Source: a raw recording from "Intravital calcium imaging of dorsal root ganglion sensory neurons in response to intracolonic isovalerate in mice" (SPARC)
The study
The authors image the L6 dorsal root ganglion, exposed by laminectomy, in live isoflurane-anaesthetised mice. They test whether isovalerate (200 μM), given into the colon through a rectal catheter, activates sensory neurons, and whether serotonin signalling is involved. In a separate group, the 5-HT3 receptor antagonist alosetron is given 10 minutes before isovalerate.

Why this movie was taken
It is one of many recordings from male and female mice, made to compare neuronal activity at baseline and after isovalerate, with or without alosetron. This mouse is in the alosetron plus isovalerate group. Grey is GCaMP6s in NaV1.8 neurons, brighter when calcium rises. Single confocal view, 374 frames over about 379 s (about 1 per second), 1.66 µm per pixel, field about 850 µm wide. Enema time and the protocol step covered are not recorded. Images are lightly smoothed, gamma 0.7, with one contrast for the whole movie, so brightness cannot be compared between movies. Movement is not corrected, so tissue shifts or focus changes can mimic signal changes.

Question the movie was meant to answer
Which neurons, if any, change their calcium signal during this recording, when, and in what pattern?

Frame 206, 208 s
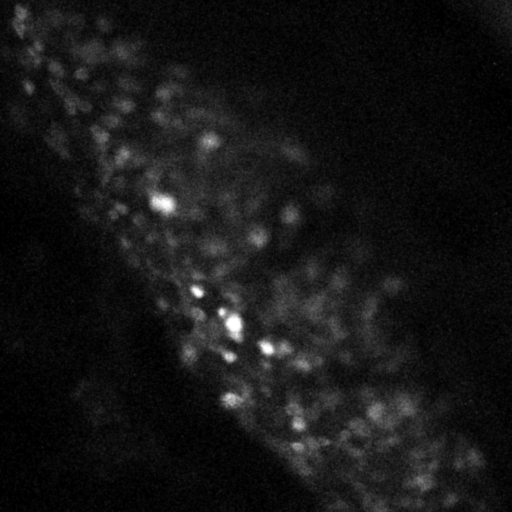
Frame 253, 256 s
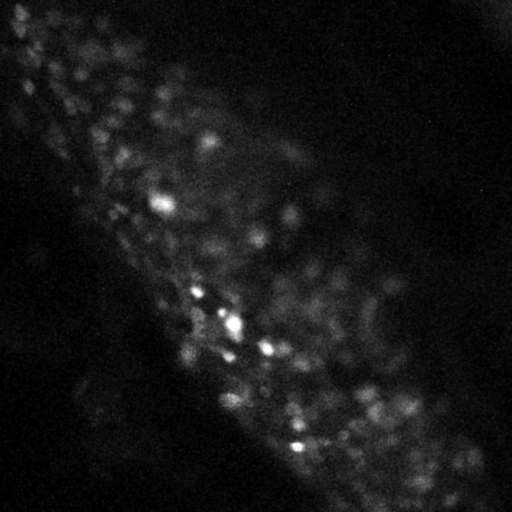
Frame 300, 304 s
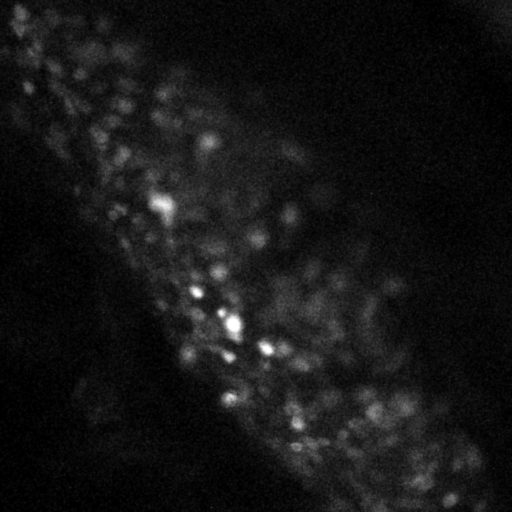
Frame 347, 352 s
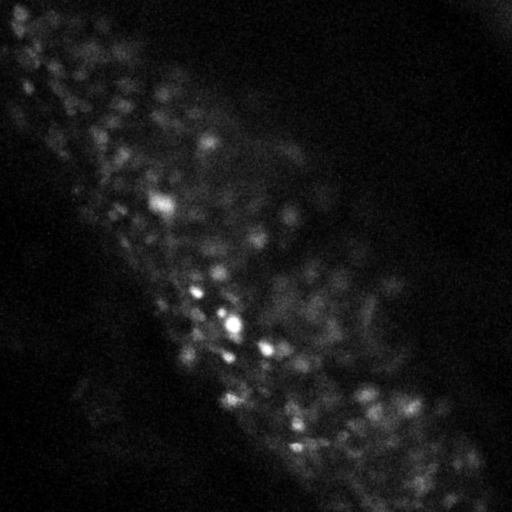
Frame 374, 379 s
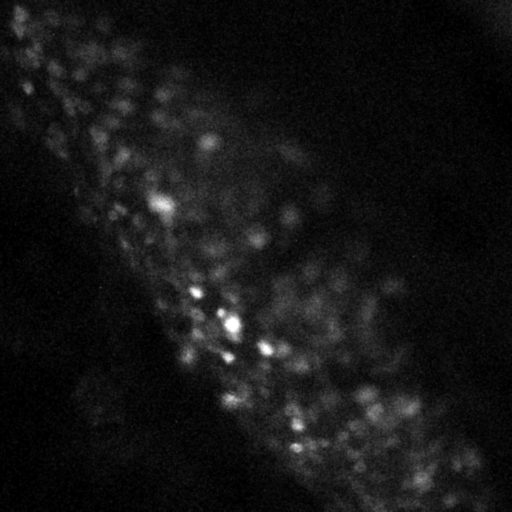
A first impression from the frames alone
One event near 273 s engages otherwise separate groups and coincides with lasting changes in some cells. Seen: within about three seconds the edge group, the two deeper somata and a far-end soma all rise. The soma above the central cluster begins a plateau of about 90 s, the profile below the touching pair becomes repeatedly active, and the small edge neuron starts its longest plateau (273 to 293 s). Known: nociceptors can keep firing after a brief stimulus if mediators linger or the stimulus persists. Inference: this looks like a step to a new input state, such as a strong organ contraction, fluid delivery or handling, rather than one more burst. The cells recover at different times, so a simple shared artefact would not produce it. It is a single event and the enema time is unknown.

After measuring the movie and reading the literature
Joint nerve-cell burst, then two stay active
In one live mouse, several sensory nerve cells brightened within about three seconds, and 2 of 33 measured spots then stayed bright for over a minute, but the core group had burst together many times before, so this is probably a stronger version of ordinary shared input and its cause is untested.

The cause cannot be tested here: neither enema time nor organ pressure is recorded. The strictest statistical test is also negative. Among 19 cells outside the habitually bursting edge group, six have onsets near frame 269, p 0.011 for that time but 0.12 after allowing for all 12 group bursts, and 0.48 without the deep pair.

What is seen is real. At about 272 s the two deep somata, the far-end soma, several edge cells, the profile below the bright pair and the soma above the central cluster reach half-rise within frames 268-271. Tissue moves by at most 0.2 pixel and reference cells show no upward step. Every frame was used without averaging, so the coincidence is not made by excerpting; display clipping only spoils the small edge neuron's plateau.

Two of 33 spots stay raised for 50 frames or more in the whole recording, and both start at frames 269-270: the profile below the pair, for 80 frames, and the soma above the cluster, for about 90. Two independent starts this close would be about 1.5% likely, though this was chosen after seeing them. A wider test of sustained steps gives opposite answers for short and long windows.

The first reader's account needs trimming. The edge cells burst together 12 times, and the profile below the pair joins nine of these; it was not newly recruited. Edge responses at 269 are about the size of those at 246 and 336 in one cell, largest in another and smaller than at 127 in two. The deep pair had oscillated since frame 204 and fires so often that its participation says little. All-spot synchrony (12 of 33, limit 9) mainly reflects the edge group.

Joint onsets occur in two of five other movies, a female and a male given isovalerate without alosetron. None of the five shows a joint onset followed by a rise of 50 frames (0 of 93 spots), and three have few active cells.

The simplest account is shared peripheral input, perhaps gut or body movement, to scattered afferents that adapt differently; this is inference, and chance overlap is a serious rival. L6 holds most mouse colorectal afferents, but these neurons are not identified as such. The nearest opened paper, PMC12140901, describes clustered firing of adjacent neurons in injured ganglia, absent in sham. What remains new is two cells, once, in one mouse. A ganglion-wide 'new input state' is not supported.

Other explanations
1. Chance overlap of a regular edge-group burst with independent onsets (about 30%). For: 12 bursts whose +/-3 frame windows cover 22% of the movie, conditional p 0.12 and 0.48, deep-pair rhythm. Against: both long rises start within 1-2 frames of each other and of the burst (about 1.5% for each other, post hoc).
2. Enema or other experimenter stimulus at about 272 s (about 10%, additional to the unspecified input above). For: lasting change in 2 cells. Against: no log, no movement or brightness jump, group bursts from 20 s, deep pair active from about 207 s. Untested.
3. Coupling or intraganglionic triggering such as vascular-motion clustered firing (about 4%). Against: scattered, not adjacent, cells; PMC12140901 saw none in sham ganglia. Vessels not imaged; untested.
4. Focus, motion or display artefact (about 1%). Against: shift at most 0.2 px, steady references, flat backgrounds, rises within single somata with different decays.

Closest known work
Nearest opened: PMC12140901 (passages): in vivo DRG calcium imaging with neurons firing together; same: recurrent simultaneous multi-cell events in vivo. Differs: nerve-injured mice, adjacent cells, vessel movement as trigger, never in sham. PMC6513768 (opened passages): 791 mouse colorectal afferents, 90.8% in L6, responding to distension or shear; same ganglion and plausible input; differs: ex vivo, timed stimulus. PMC11017743 (opened passages): spontaneous activity in L4 DRG with GCaMP6s in inflammation; same method, no synchrony passage returned. PMC7991386 (listing only): optical recording of visceral afferents. PMC12925874 (listing only). Left as new: two L6 cells with minute-long rises starting with a scattered group burst, in one mouse.

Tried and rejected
Motion, focus and duplicate frames: no jump. Raw-data handling: the traces come from every decoded frame, with no frame averaging or excerpting; display smoothing, gamma and clipping cannot create onsets in separate cells but do distort amplitudes, and gamma was inverted approximately. Whole-population shuffle as proof of a special event: rejected, as it mostly detects the edge group's habit; conditional test used. Deep-pair phase test: weak autocorrelation (0.20-0.25) and near-continuous onsets make it uninformative. Step coincidence depends on window, so not relied on. My earlier statement that cells in male 8-1-197 stay up 25-30 frames is corrected to one spot for 23 frames. A check stopped with an error after cell (452,497); later cells were analysed in a check. Not possible here: alignment to enema log or organ pressure, vehicle enema.

